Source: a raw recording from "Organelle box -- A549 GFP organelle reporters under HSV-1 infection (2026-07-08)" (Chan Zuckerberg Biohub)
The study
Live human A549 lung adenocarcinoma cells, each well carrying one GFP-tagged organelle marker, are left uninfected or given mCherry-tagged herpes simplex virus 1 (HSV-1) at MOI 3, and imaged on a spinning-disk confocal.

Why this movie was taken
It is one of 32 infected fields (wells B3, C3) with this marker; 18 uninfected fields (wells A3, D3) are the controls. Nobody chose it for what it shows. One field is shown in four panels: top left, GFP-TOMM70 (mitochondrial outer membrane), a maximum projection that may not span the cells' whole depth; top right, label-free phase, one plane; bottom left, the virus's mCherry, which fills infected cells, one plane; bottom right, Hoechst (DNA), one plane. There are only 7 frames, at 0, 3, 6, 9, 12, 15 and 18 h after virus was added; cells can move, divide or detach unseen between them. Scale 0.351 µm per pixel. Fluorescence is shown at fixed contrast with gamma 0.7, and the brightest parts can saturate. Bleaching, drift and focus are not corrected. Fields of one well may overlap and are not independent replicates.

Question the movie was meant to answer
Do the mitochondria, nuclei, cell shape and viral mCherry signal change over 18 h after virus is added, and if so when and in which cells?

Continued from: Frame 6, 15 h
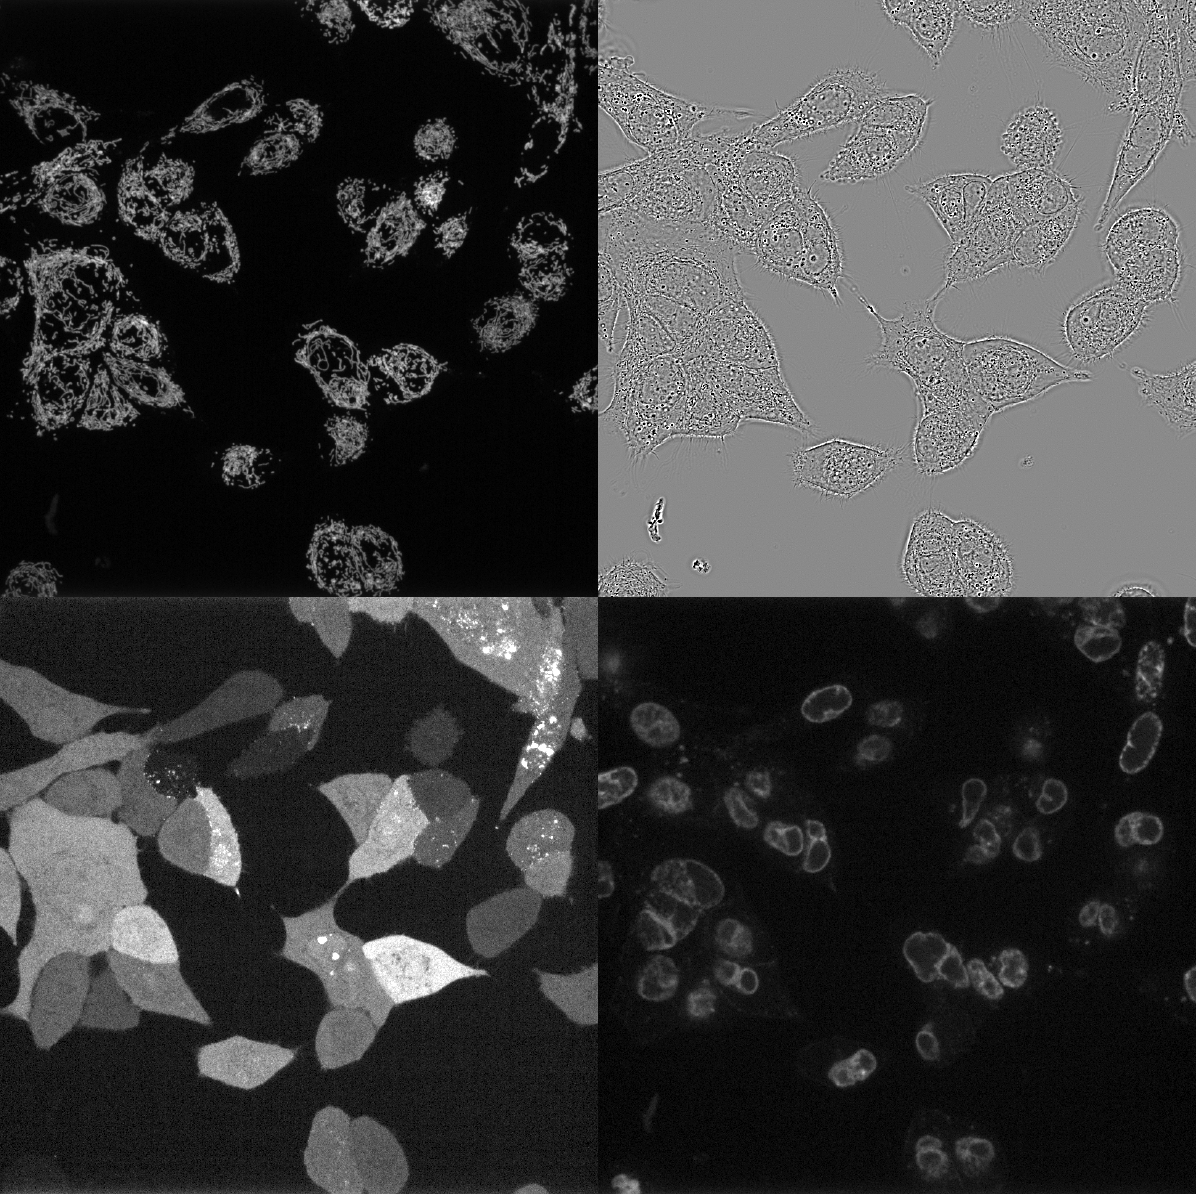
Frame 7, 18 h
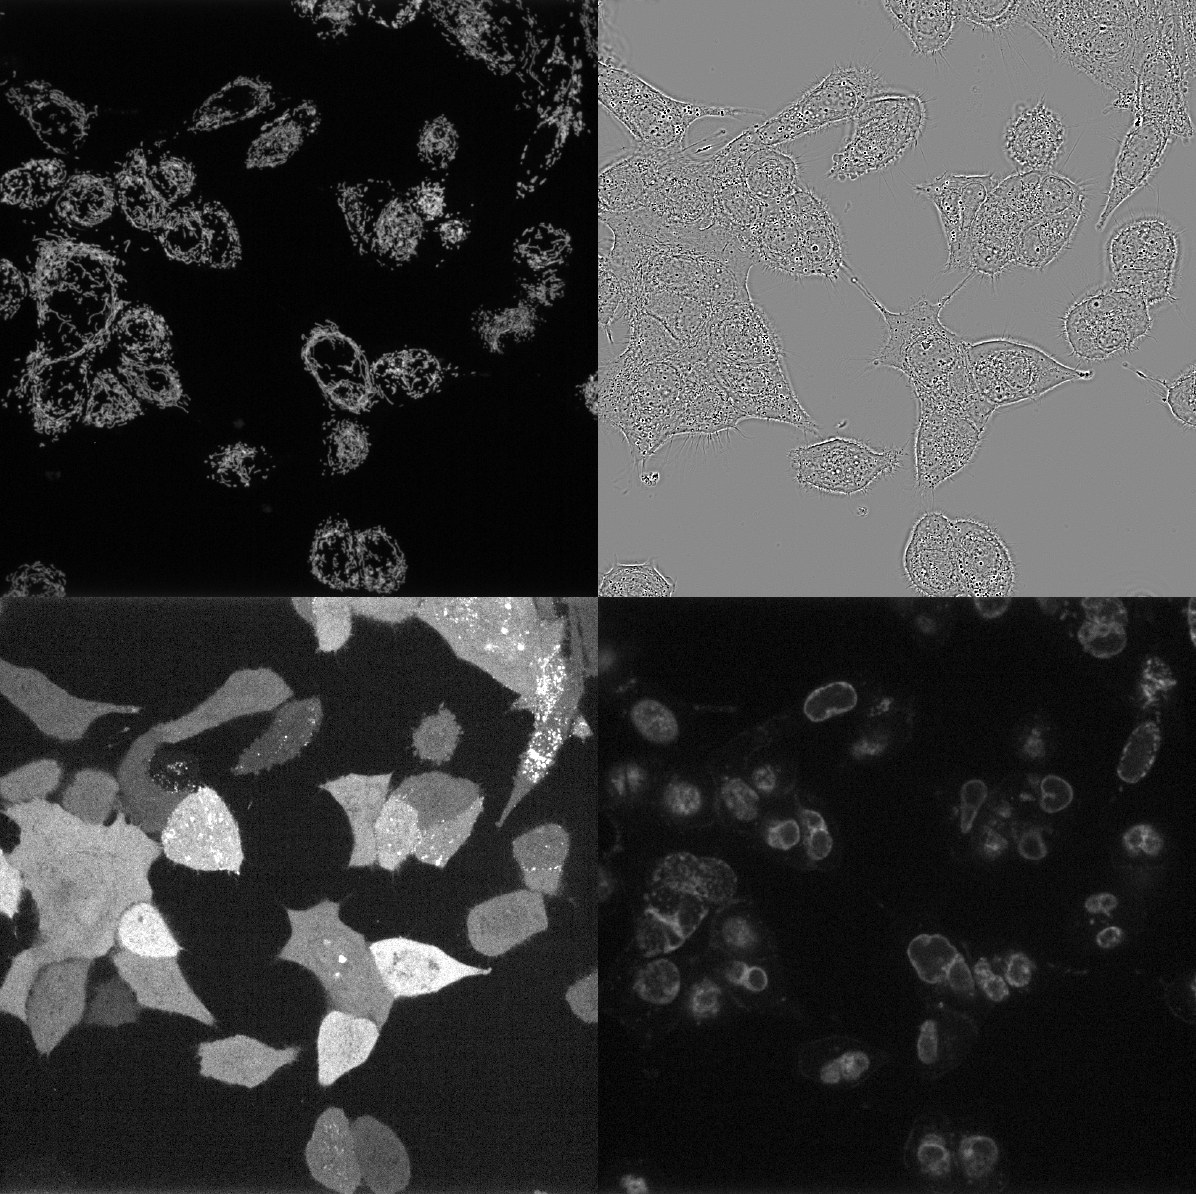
Viral expression is still building in late starters, such as the cell below the central group, which climbed from moderate to among the brightest, but the first two expressers and the large left-sheet cell have stopped brightening. Some infected cells may now be sharing cytoplasm. In the pair at the right edge of the left-hand group, a bright, granular cell and its dimmer neighbour now appear as one evenly bright profile, while Hoechst still shows separate nuclei. In the formerly blebbing pair near the top, a fourfold step in mCherry and the dividing line between the cells have both disappeared, leaving one level just below the brighter partner's and well above the dimmer one's. Viral glycoproteins can fuse cells and this fits mixing, but overlap or a rapid rise in the dimmer cell could look the same in one plane. The granule-bearing neighbour has only weak diffuse mCherry, so uptake and a slow or late infection both remain possible.

Mitochondria are drawing inward in some cells: the central cell's threads now ring its cleared nucleus, and radial threads in the lower left sheet have become shorter, clustered pieces. The large left-sheet cell keeps long tubules despite strong mCherry, so fragmentation is not a uniform consequence. TOMM70 signal within mitochondria has fallen about 43% since 0 h, against 25–29% in uninfected fields, so the infected cells probably lose marker beyond bleaching, perhaps through host shutoff. Rimmed nuclei persist, and most cells remain attached.

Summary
HSV-1 delivers its DNA to the nucleus, expresses viral genes and builds replication compartments, while the mitochondria continue to depend on fusion, division and transport. No cell showed mCherry at 0 h, and one was barely detectable at 3 h. By 6 h two cells had clearly established viral expression, with a few others faint. About seventeen had done so by 9 h, most by 12 h and nearly all by 15 h; late starters still rose at 18 h while the early leaders levelled off. The stagger could reflect different starting times within the first inoculum, and later some spread by progeny. Nuclei changed from textured chromatin to thin Hoechst rims and septa around cleared spaces, first clearly at 6 h and widely by 15 h, as expected of replication compartments, and in some cells before mCherry was clear. The island opened and blebbed around 6–9 h, then partly respread, whereas uninfected islands kept spreading. Mitochondria varied: some cells gathered short pieces around or beside the nucleus, while others kept long tubules, and TOMM70 signal fell. Most cells remained attached.

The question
Largely answered. Viral mCherry clearly rises, from one barely visible cell at 3 h and two clear ones at 6 h to nearly all by 15 h; three uninfected fields stay at background. Nuclei change convincingly: rimmed, cleared nuclei are absent at 0 h, plain from 6 h in the first expresser and common by 15 h, and they were not seen in the uninfected fields. Hoechst dimming is shared with those fields and is not a viral marker by itself. Shape changes too: cell cover falls by about a fifth between 3 and 9 h here and falls in two other infected fields, but rises in all three uninfected ones, so retraction goes with infection although many retracting cells were still mCherry-negative. Mitochondrial shape changes in only some cells: the first expresser's mitochondria collapse to one side by 15 h and the central cell's ring its nucleus at 18 h, but a strongly positive left-sheet cell keeps long tubules. In other cell types HSV-1 has been reported both to elongate mitochondria near the nucleus (PMC11045090) and to fragment them (PMC6132932). TOMM70 signal within mitochondria falls about 43%, against 25–29% in uninfected fields, though the cause is not shown. Three-hour gaps limit timing and identity, and cells below detection cannot be called uninfected.

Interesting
1. The first expresser's mCherry rises until 15 h and is flat to 18 h, as are the right-margin cell and the large left-sheet cell, while later starters overtake the first. Its mitochondria become clumped and scattered over the same period. Failing synthesis, balanced turnover or energy supply could limit it. I am moderately sure of the plateau, which rests on one interval, but not of the cause. Tracking mCherry against a membrane-potential dye and ATP sensor across many cells would test this.

2. Two pairs of cells that differed in mCherry at 15 h each appear as one even profile at 18 h; in one, the level lies between the two earlier levels, as mixing would give. A large left-sheet cell is evenly filled over several nuclei already by 12 h. Virus-driven fusion is possible, but pre-existing multinucleation or overlap is not excluded, so confidence is low to moderate. Mixing cells with different cytoplasmic labels, imaging membranes in depth and blocking gB or gH would test it.

3. Upper-right cells fill with bright mCherry granules, and a left-hand neighbour has granules with only weak diffuse signal from 12 to 18 h. Lysosomal protein, uptake from neighbours or a stalled infection would fit; I am sure of the granules, not their identity. LAMP1 labelling, endocytosis inhibitors and staining for early viral proteins would distinguish these.

